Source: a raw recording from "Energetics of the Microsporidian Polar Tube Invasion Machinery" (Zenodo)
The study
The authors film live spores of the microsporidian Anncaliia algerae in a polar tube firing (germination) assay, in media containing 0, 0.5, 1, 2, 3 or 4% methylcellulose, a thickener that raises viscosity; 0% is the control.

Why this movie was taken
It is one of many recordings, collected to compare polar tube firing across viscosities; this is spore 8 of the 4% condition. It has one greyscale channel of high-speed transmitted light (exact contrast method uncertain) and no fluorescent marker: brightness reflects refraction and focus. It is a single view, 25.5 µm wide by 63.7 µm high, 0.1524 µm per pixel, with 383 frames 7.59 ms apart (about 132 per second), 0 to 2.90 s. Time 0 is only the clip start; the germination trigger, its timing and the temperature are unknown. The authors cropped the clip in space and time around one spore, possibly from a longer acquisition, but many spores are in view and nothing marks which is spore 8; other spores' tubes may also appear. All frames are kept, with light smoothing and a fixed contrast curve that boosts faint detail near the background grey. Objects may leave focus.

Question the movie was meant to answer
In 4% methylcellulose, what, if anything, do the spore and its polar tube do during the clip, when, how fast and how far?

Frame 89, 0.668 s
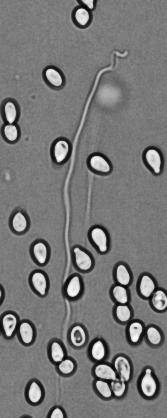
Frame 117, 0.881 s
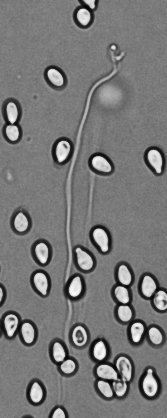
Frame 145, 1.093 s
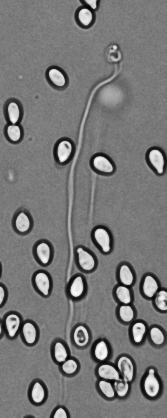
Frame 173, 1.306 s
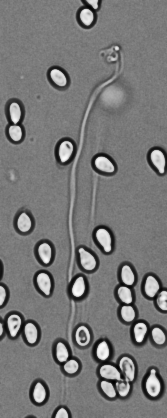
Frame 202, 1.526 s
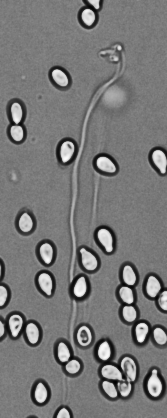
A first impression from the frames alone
Stasis ends in an abrupt discharge: the spore and shaft still look full when sporoplasm emerges, suggesting a gated exit rather than slow transit alone. Seen: the tube stops gaining reach by about 0.9 s. The visible spore end stays bright and the shaft keeps its contrast until sporoplasm appears at 2.194 s. Between about 2.23 and 2.35 s the tip body inflates, the shaft fades along its whole length, and the spore becomes a dark-centred shell. Known: another microsporidian shows stasis during sporoplasm passage. Inference: if cargo had been leaving steadily for over 1 s, the spore should have dimmed before emergence. Late, near-simultaneous loss instead suggests that a packed tube was held behind a closed or incompletely everted tip, and that opening it released stored pressure. The notes read the pause as cargo in transit, so this is a distinct, testable alternative. Caveats: only the spore's anterior end is visible before about 2.3 s, and inflowing water or a swelling vacuole could keep it bright.

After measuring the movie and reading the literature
Slow tip creep, then one abrupt cargo discharge
In two spores of this parasite, one in thickened and one in plain medium, the tip of the fired tube kept creeping for over half a second, and then cargo left and the whole tube thinned within about a tenth of a second.

The test that would decide the gate, labelled tip and cargo in a wholly visible spore, cannot be run on these files. The reader's main supporting point, an unchanged spore, came out against in this movie.

A microsporidian infects by turning a long tube inside out and forcing its cell contents through it. The reader proposed that cargo was held behind a closed tip and released at once.

The abrupt ending is seen cleanly in 2 of 6 movies: this one and a control without thickener. Here a tip body appears at frame 290 and reaches 1.88 µm by f308. Mid-shaft contrast holds (15.5 at f288) and falls to 6.8 by f310, while an older tube does not change. Half-drops over 29 µm fall within about three frames; in the control, over 39 µm, likewise. The shaft then straightens and the spore is pulled about 7 µm tipward. Two more movies show late emergence with poor focus, and two show none before they end.

The spore is not unchanged: a dark spot grows from about f190, the minimum falling from 190 to 147 before emergence, against a flat neighbour. It may be a vacuole. In the control the spore was flat from f200 to f269, then began to change before the clear tip change.

Nor is the pause static. With rigid shift removed, the tip region changes above noise in 3 of 4 movies tested; the fourth is defocused. That the tube is still everting, and that ending eversion opens an outlet, is inference.

The order of events is mixed. Tip bulb before spore plunge, and earliest 20% drops near the tip, suit an opening. Spore change before shaft thinning in both clean movies, and a body seemingly too large for the tube lumen alone, suit a push. The control shows no sudden spore plunge, which speaks against a visible buckling event there. I cannot tell.

In print: the pause and abrupt expulsion are described for this species (PMC7526891; source paper, a check, which favours buckling or bubble formation), and delayed opening of a closed distal end is already offered in a review (PMC10381864). What I did not find in the passages read is slow tip creep during the static phase. It rests on few unlabelled, single-plane movies.

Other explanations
1) Closed or incompletely everted tip acting as a gate (the reader's idea). For: largely steady shaft contrast at mid-shaft, hollow bulb at f290 that fills afterwards, 20% drops earliest near the tip, recoil; in 0% Spore-10 the curl starts changing at about f286, before the shaft falls at f294-298. Against: the unchanged-spore argument fails here; in 0% Spore-10 spore variation is flat (83.1-83.3, f200-f269) but falls from about f270 (82.4, then 80.4), before the clear tip change. Near-simultaneous thinning is equally expected from a push. About 0.4.
2) Sudden push from the spore (wall buckling or bubble formation; source paper). For: spore change precedes shaft thinning in both clean movies; the implied body volume rises about 2.9 µm3 between f298 and f308, near the published 3.3 µm3 mean spore loss and above a 100-190 nm lumen about 60 µm long (0.5-1.7 µm3; rough). Against: in this movie the tip bulb precedes the spore's plunge; in 0% Spore-10 there is no plunge, only a slow fall (81.0 to 77.3, f282-304); buckling is not seen; the body may swell. About 0.4.
3) Steady slow transit alone: does not give the abrupt shaft drop. About 0.15.
4) Focus, drift or splicing: not the main cause here. About 0.03.
5) The dark spot is a growing vacuole or rearrangement, not emptying: not excluded. This bears on what the spot means and competes with none of the above.

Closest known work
Nearest: PMC10381864 (opened), a review stating that the distal tube end may remain closed and that delayed opening may explain the pause in nuclear movement, beside a loss-then-rise of driving force. The reader's hypothesis is therefore in print; left as new is only label-free timing and slow tip creep.
PMC10942582 (opened): same species, pause then abrupt expulsion, explained by a push from the spore.
PMC7526891 (opened): same species; a static phase 'where the PT length does not change', cargo ejection at about 1.6 s, nuclei pausing in 7 of 7 movies, hooked tip, less waviness as cargo emerges. Differs: here the tip creeps in that phase.
PMC10931468 (opened): Vairimorpha necatrix; stasis during sporoplasm passage, wide filled and narrow empty tubes. Differs: another species, static tomograms for tube width.

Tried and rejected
Travelling contrast front: half-drops unordered within about 3 frames, but 20% drops earliest near the tip. First shaft measure contaminated at some heights; replaced in a check. First tip-body threshold caught the tangle; redone in a check. Brightness near the apex, mean brightness of the 0% spore and a fixed box on 4% Spore-2 were uninformative. Tangle change as whole-tangle movement: removing the best rigid shift leaves most of it in this movie and 0% Spore-10; in 2% Spore-8 up to about half was shift, with 8.0-9.3 left against 1.7-1.8. Skeleton length unreliable before f177 and after f273. Registration, averaging of a few frames and the contrast curve could blur timing by a few frames; they do not create a drop absent from the static tube. Sub-pixel drift (about 0.3 px) is too small for the spore dimming (row 416 minimum 182 to 123, f201 to f286). Single-plane projection and the authors' crop remain real limits: length out of plane and most of the spore are unseen.

